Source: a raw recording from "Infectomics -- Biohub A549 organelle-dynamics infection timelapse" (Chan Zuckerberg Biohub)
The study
Live A549 human lung adenocarcinoma cells carrying a fluorescent organelle reporter were imaged in 3D over time on Mantis, a combined label-free and light-sheet microscope, either uninfected or infected with Zika or dengue virus. The collection was made to follow organelles and infection.

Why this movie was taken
It is one of 12 dengue fields (MOI 5; wells B2, C4) with this marker, here well C4; 12 uninfected fields are the control. It was not chosen for what it shows. Top: fluorescence, green = SEC61B (endoplasmic reticulum), magenta = mCherry viral infection sensor. From general knowledge, not the record, such sensors are anchored in the ER and move into the nucleus once cut by the viral protease. Bottom: label-free phase of the same field, one plane. 50 frames, 26.6 min apart, from 3.5 h to 25.24 h after infection (archive timing); virus addition is not filmed. 0.182 µm per pixel. Frame 40 is empty in the archive and shown black. Fluorescence is a projection that may not span the cells' whole depth, with fixed contrast and gamma 0.7; the brightest parts can saturate. No bleaching, drift or focus correction. Fields of one well may overlap.

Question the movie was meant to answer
Do the ER marker, the sensor's location and cell appearance change over time after dengue virus is added, and if so when and in which cells?

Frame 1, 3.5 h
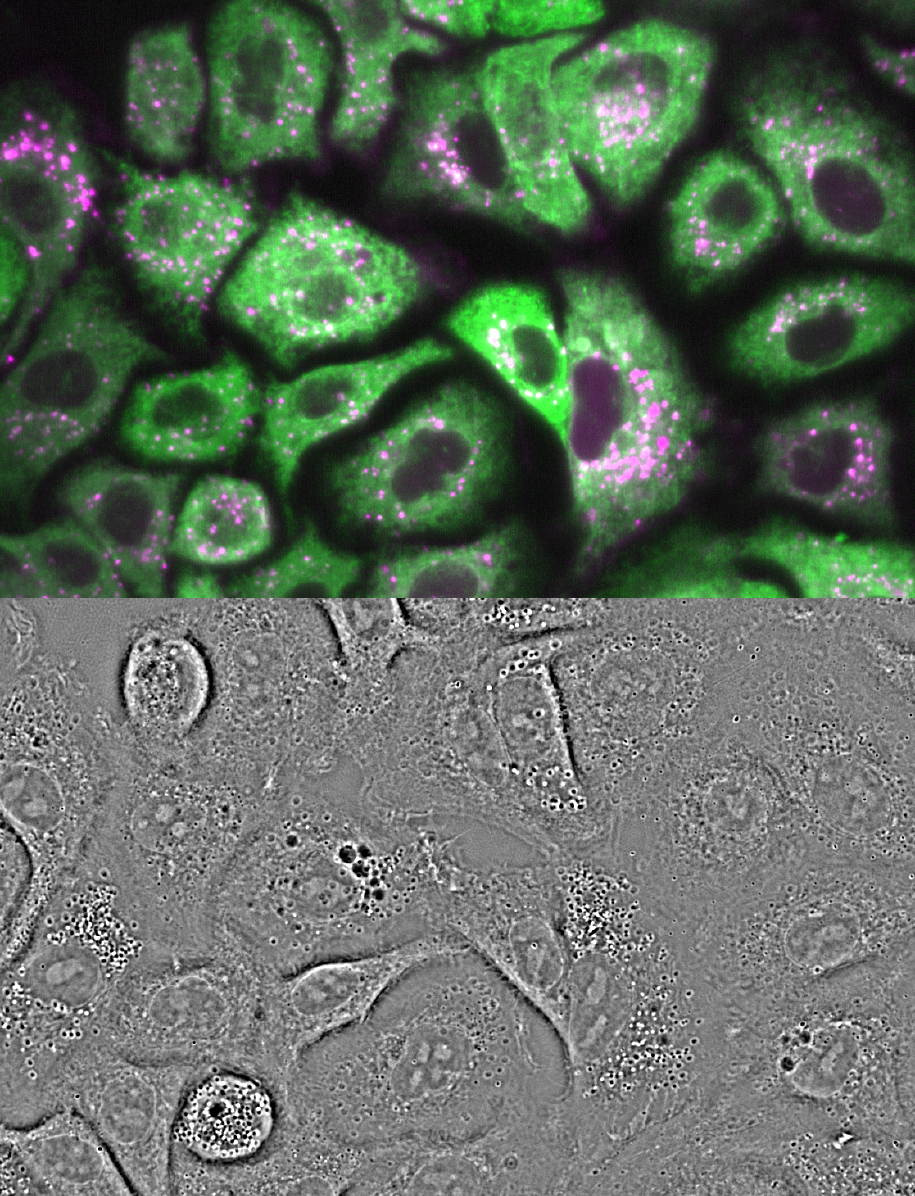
These A549 lung epithelial cells carry two ER-linked reporters, one for the organelle and one for infection. SEC61B, part of the translocon that threads new proteins into the ER, fills the cytoplasm with a dense network and outlines the nuclei as dark ovals. Its level varies several-fold between neighbours, probably through differing reporter expression.

Dengue virus is known to enter by endocytosis and translate its genome as one polyprotein at the ER, where NS2B-NS3 protease helps cut it and the membranes are remodelled into replication sites. If the mCherry sensor works like similar designs, that protease would free it to enter the nucleus, so the movie can ask which cells switch, when, and whether their ER changes.

At 3.5 h there is no clear switch: the sensor sits mainly in cytoplasmic puncta, often clustered beside the nucleus, and most nuclei hold little. These puncta may be lysosomes retaining degradation-resistant mCherry. One large, puncta-rich cell has a faintly filled nucleus, which could be leak or high expression as easily as early cleavage; its later course will tell. In phase, most cells are spread, with intact nuclei and nucleoli; several are packed with refractile granules or vacuoles, probably lipid-rich or endolysosomal. Two compact, rounded cells may be dividing, poorly attached or stressed.

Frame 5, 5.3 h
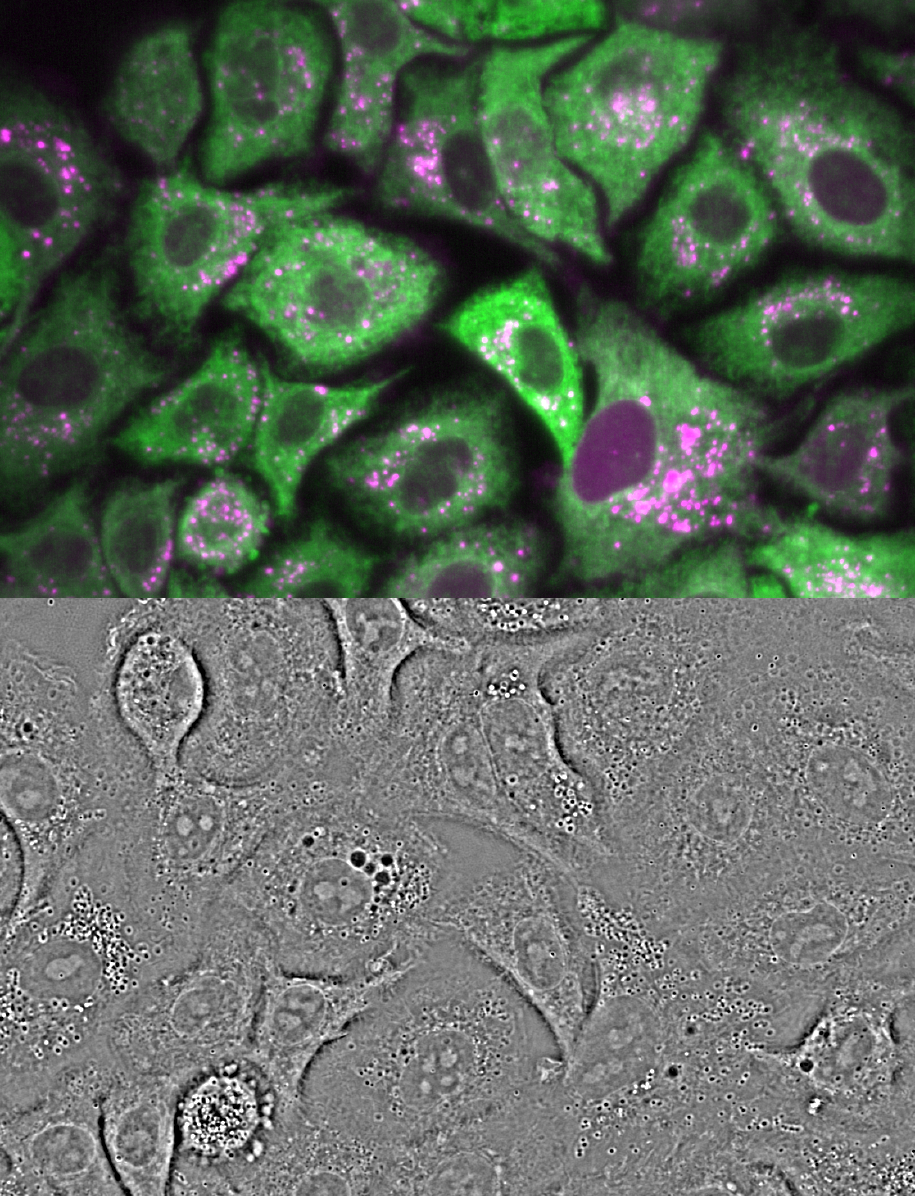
The large, puncta-rich cell flagged earlier is slowly accumulating more sensor in its nucleus. The nuclear signal climbs by about half between 3.5 and 5.3 h while most neighbouring nuclei stay dim, and the nucleus itself goes from narrow and indented to a broad oval. A similarly puncta-rich uninfected cell also has a faintly filled nucleus, but its signal does not rise, so leak or high expression could explain the starting level better than the climb. Early NS2B-NS3 cleavage is the likelier cause of the climb, although one cell is thin evidence and its cytoplasmic puncta remain abundant. SEC61B still fills its cytoplasm, with no gross ER collapse. The vacuolated cell beside it draws into a narrower, pointed shape, and its nucleus also looks slightly fuller, too weakly to call.

Of the two compact cells, the granule-packed one blebs from 3.9 h onward and stays round without dividing, which favours stress or weak attachment over mitosis; blebbing alone does not show that it is dying. The other becomes pear-shaped, extending a tail, so it is probably regaining attachment. Elsewhere, cells shift their edges as in ordinary epithelial motility, with nucleoli intact.

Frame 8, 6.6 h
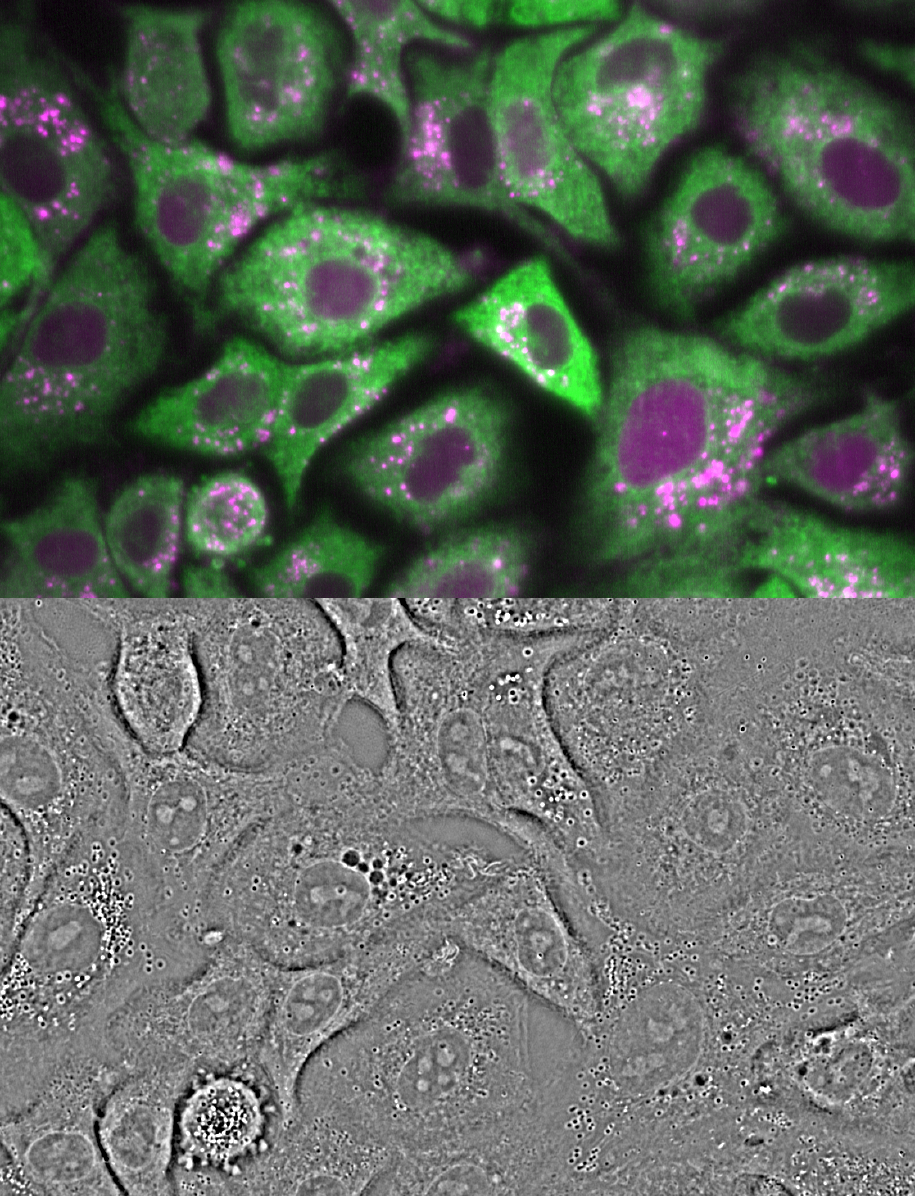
The sensor now shows faintly in many nuclei at once, including the central cell with large vacuoles and the multilobed nucleus below it. Dengue protease could be releasing the sensor, since virus at MOI 5 should reach most cells within a similar time. SEC61B haze over several of these nuclei thins in step, so a shift in imaged depth may help expose nuclear sensor. Depth cannot explain it all, because the large, puncta-rich cell's nucleus brightens by about 30% while the haze over it hardly changes. Most of the cytoplasmic sensor is still in place and puncta persist, so this is the start of a switch at most.

The vacuolated cell beside the puncta-rich one rises even faster in proportion, its nucleus filling progressively as it draws in its pointed extension. Both cells are therefore good candidates for early protease activity.

The pear-shaped cell shortens its tail and broadens its contact, supporting reattachment, while the granule-packed cell still blebs without dividing. Small gaps open and close as neighbours shift their edges, and SEC61B stays a continuous network, without gross ER collapse.

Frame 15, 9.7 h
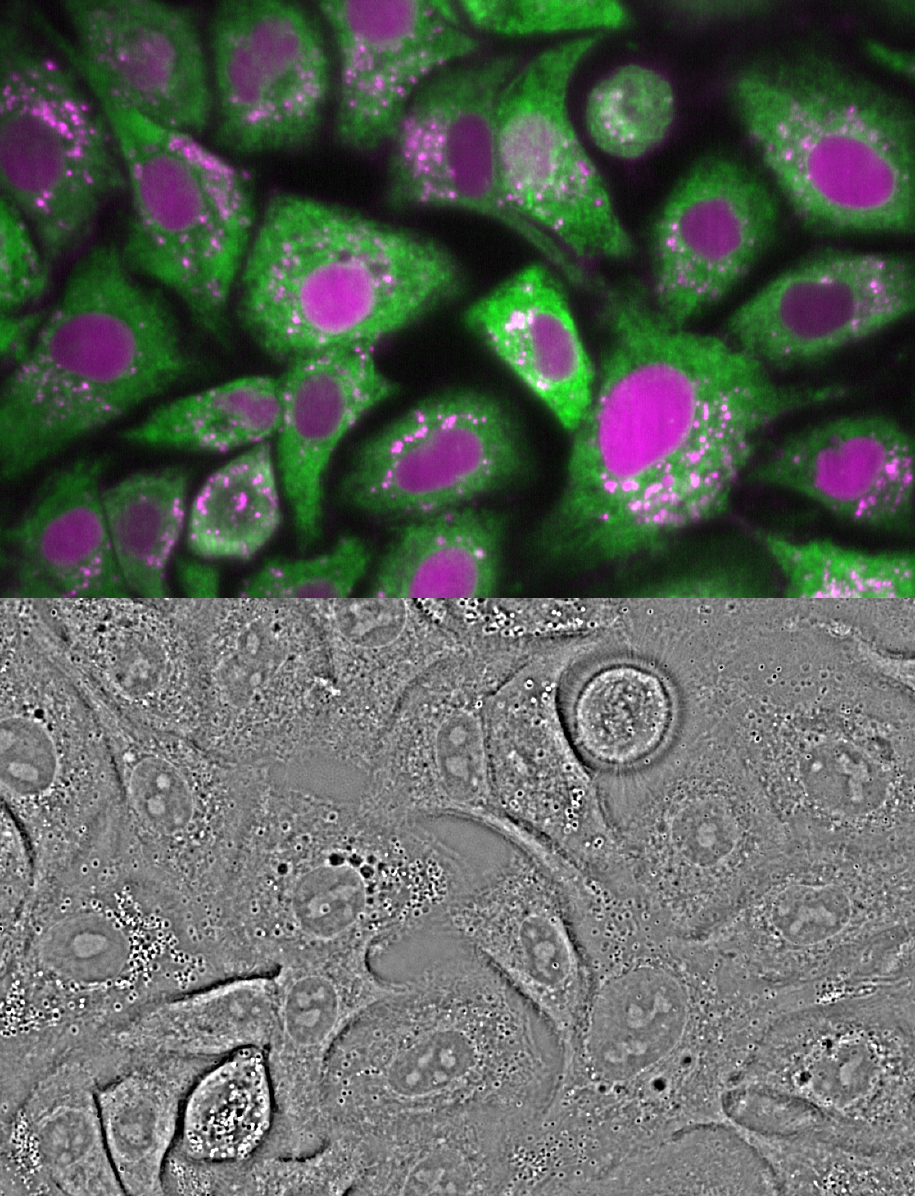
The sensor is now leaving the ER and building up in nuclei across most of the field, strong evidence for a real switch. The central vacuolated cell's nucleus and that of the large, puncta-rich cell both climb steadily, each more than doubling since 6.6 h. Upper-right and lower-edge cells follow, while others lag, including the strongly SEC61B-expressing one. Over the same hours diffuse cytoplasmic sensor falls by about 40% relative to SEC61B, so protein is moving out of one compartment into the other. Uninfected cells do the opposite: their nuclei stay dark and their cytoplasmic sensor is steady or rising, which argues against leak, rising expression or a depth shift. The likely cause is accumulating NS2B-NS3 as viral translation expands, with cells differing in protease or sensor level; a similar ER-anchored sensor began to enter nuclei about 8 h after dengue infection (PMC9640912). Puncta persist, consistent with a pool that is not cleaved. SEC61B remains a continuous network.

The granule-packed cell stops blebbing by 8.4 to 8.8 h and becomes angular as it attaches. The pear-shaped cell flattens too. A puncta-rich upper cell contracts, then becomes a smooth sphere without a visible nucleus by 9.7 h, probably entering mitosis, though detachment is possible.

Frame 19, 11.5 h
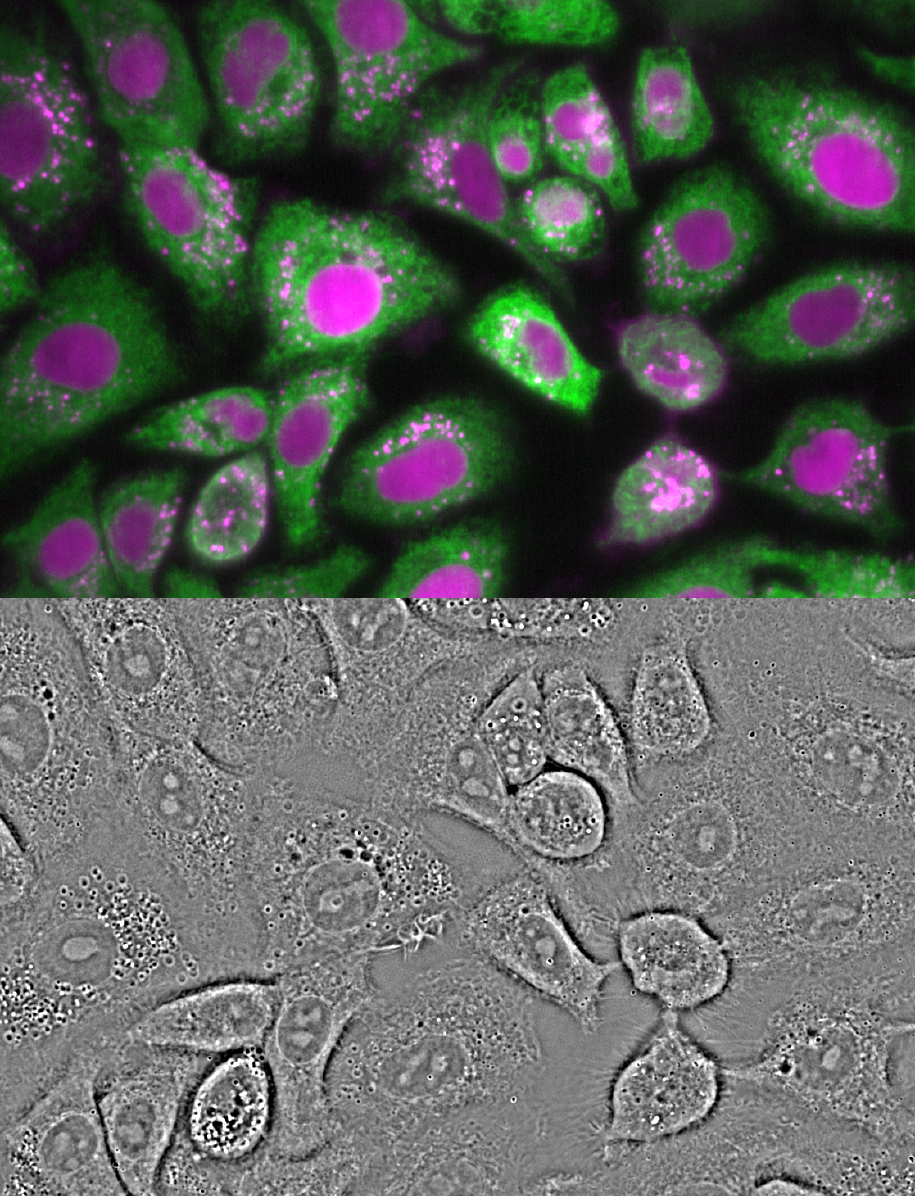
Three cells divide over this interval, and mitosis resets the sensor's location. The upper sphere becomes two daughters by 10.2 h, confirming mitosis rather than detachment; its neighbour rounds up and yields two more by 10.6 h. The large, puncta-rich cell keeps a bright nucleus until 10.6 h. By 11.0 h its nuclear sensor has spread through the cytoplasm, as expected if the nuclear envelope broke down, and by 11.5 h two daughters remain joined by a thin bridge, the puncta shared between them. The nuclear pool therefore behaves as soluble protein, while the puncta stay separate.

The upper daughters regain sensor-filled nuclei within about an hour, probably by import after envelope reassembly. A dim nucleus just after division thus says little about protease activity. Strong nuclear sensor evidently does not block division.

Among non-dividing cells, the central vacuolated cell's nucleus brightens further, and the strongly SEC61B-expressing cell still lags. SEC61B shows no general ER collapse.

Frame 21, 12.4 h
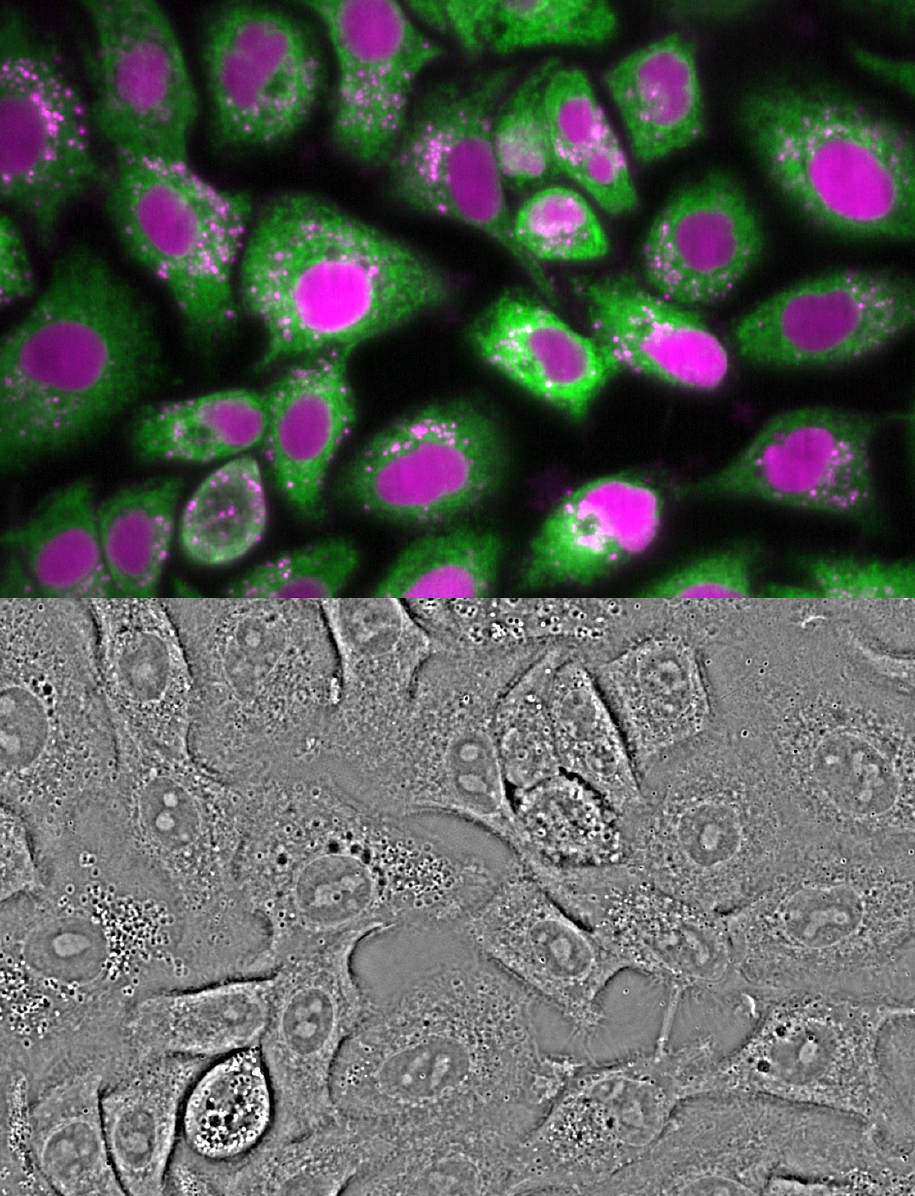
The large, puncta-rich cell's two daughters rebuild their nuclei and pull the sensor back inside within about 27 minutes. At 11.5 h the soluble sensor was still spread through both rounded daughters. By 11.9 h it is packed into small, irregular nuclei, and by 12.4 h these have swollen and smoothed while remaining among the brightest in the field. That speed favours nuclear import of already freed sensor after envelope reassembly over a fresh burst of cleavage, although new cleavage could add to it. The puncta stay in the cytoplasm beside each nucleus, supporting a separate pool. The daughters respread as they move apart, drawing their bridge into a long, thin strand still visible in phase at 12.4 h, so abscission is not clear.

Most non-dividing cells hold their nuclear sensor roughly steady, and the strongly SEC61B-expressing cell remains dimmer. The compact, vacuole-packed lower-left cell still shows puncta but no clearly filled nucleus. In the upper cluster, one small nucleus becomes blurred, possibly through overlap or defocus. SEC61B shows no widespread reorganisation.

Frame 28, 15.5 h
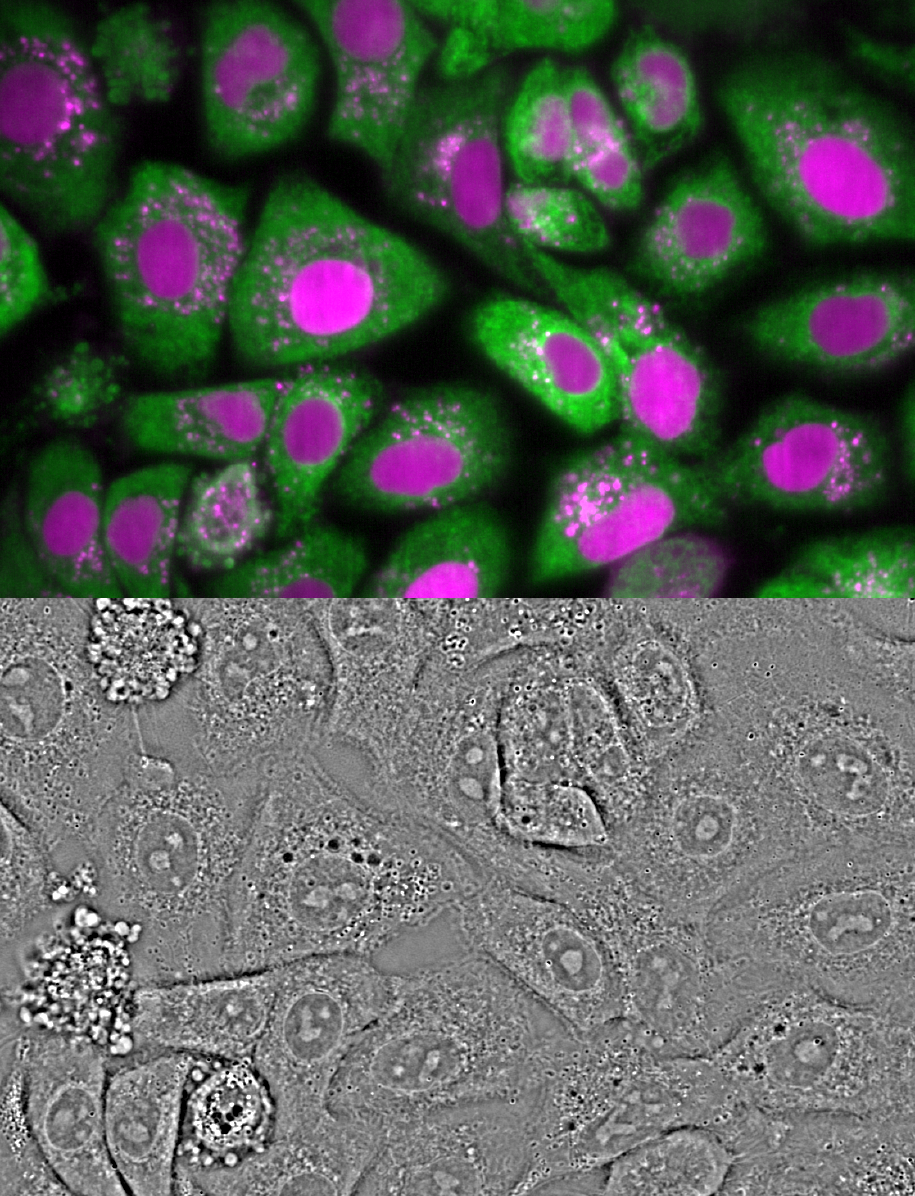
Two cells now die abruptly, the first clear cell loss in this field. The granule-rich, spread cell at the left keeps an intact, sensor-filled nucleus until 14.1 h, then by 14.6 h is a shrunken, blebbing mass with only a small remnant of sensor, soon too faint to see. The upper-left cell follows between 15.0 and 15.5 h, leaving a thin retraction fibre. Contraction with blebbing suggests apoptosis. The fading sensor could mean leakage, or a condensed nucleus lifted out of the imaged depth. Infection is the likely trigger, since three uninfected fields show no such deaths, but both cells had only moderate nuclear sensor while the brightest nuclei survive, so sensor level does not predict death here.

The compact, vacuole-packed lower-left cell, the one that blebbed and recovered earlier, blebs again from 12.8 h without a clearly filled nucleus, so its fate is open.

The two late daughters respread with their nuclei still full. Their bridge shortens and is no longer visible by 13.7 h, so abscission is probable. A lower-edge cell rounds up with diffuse sensor, perhaps entering mitosis. Surviving cells keep a continuous SEC61B network.

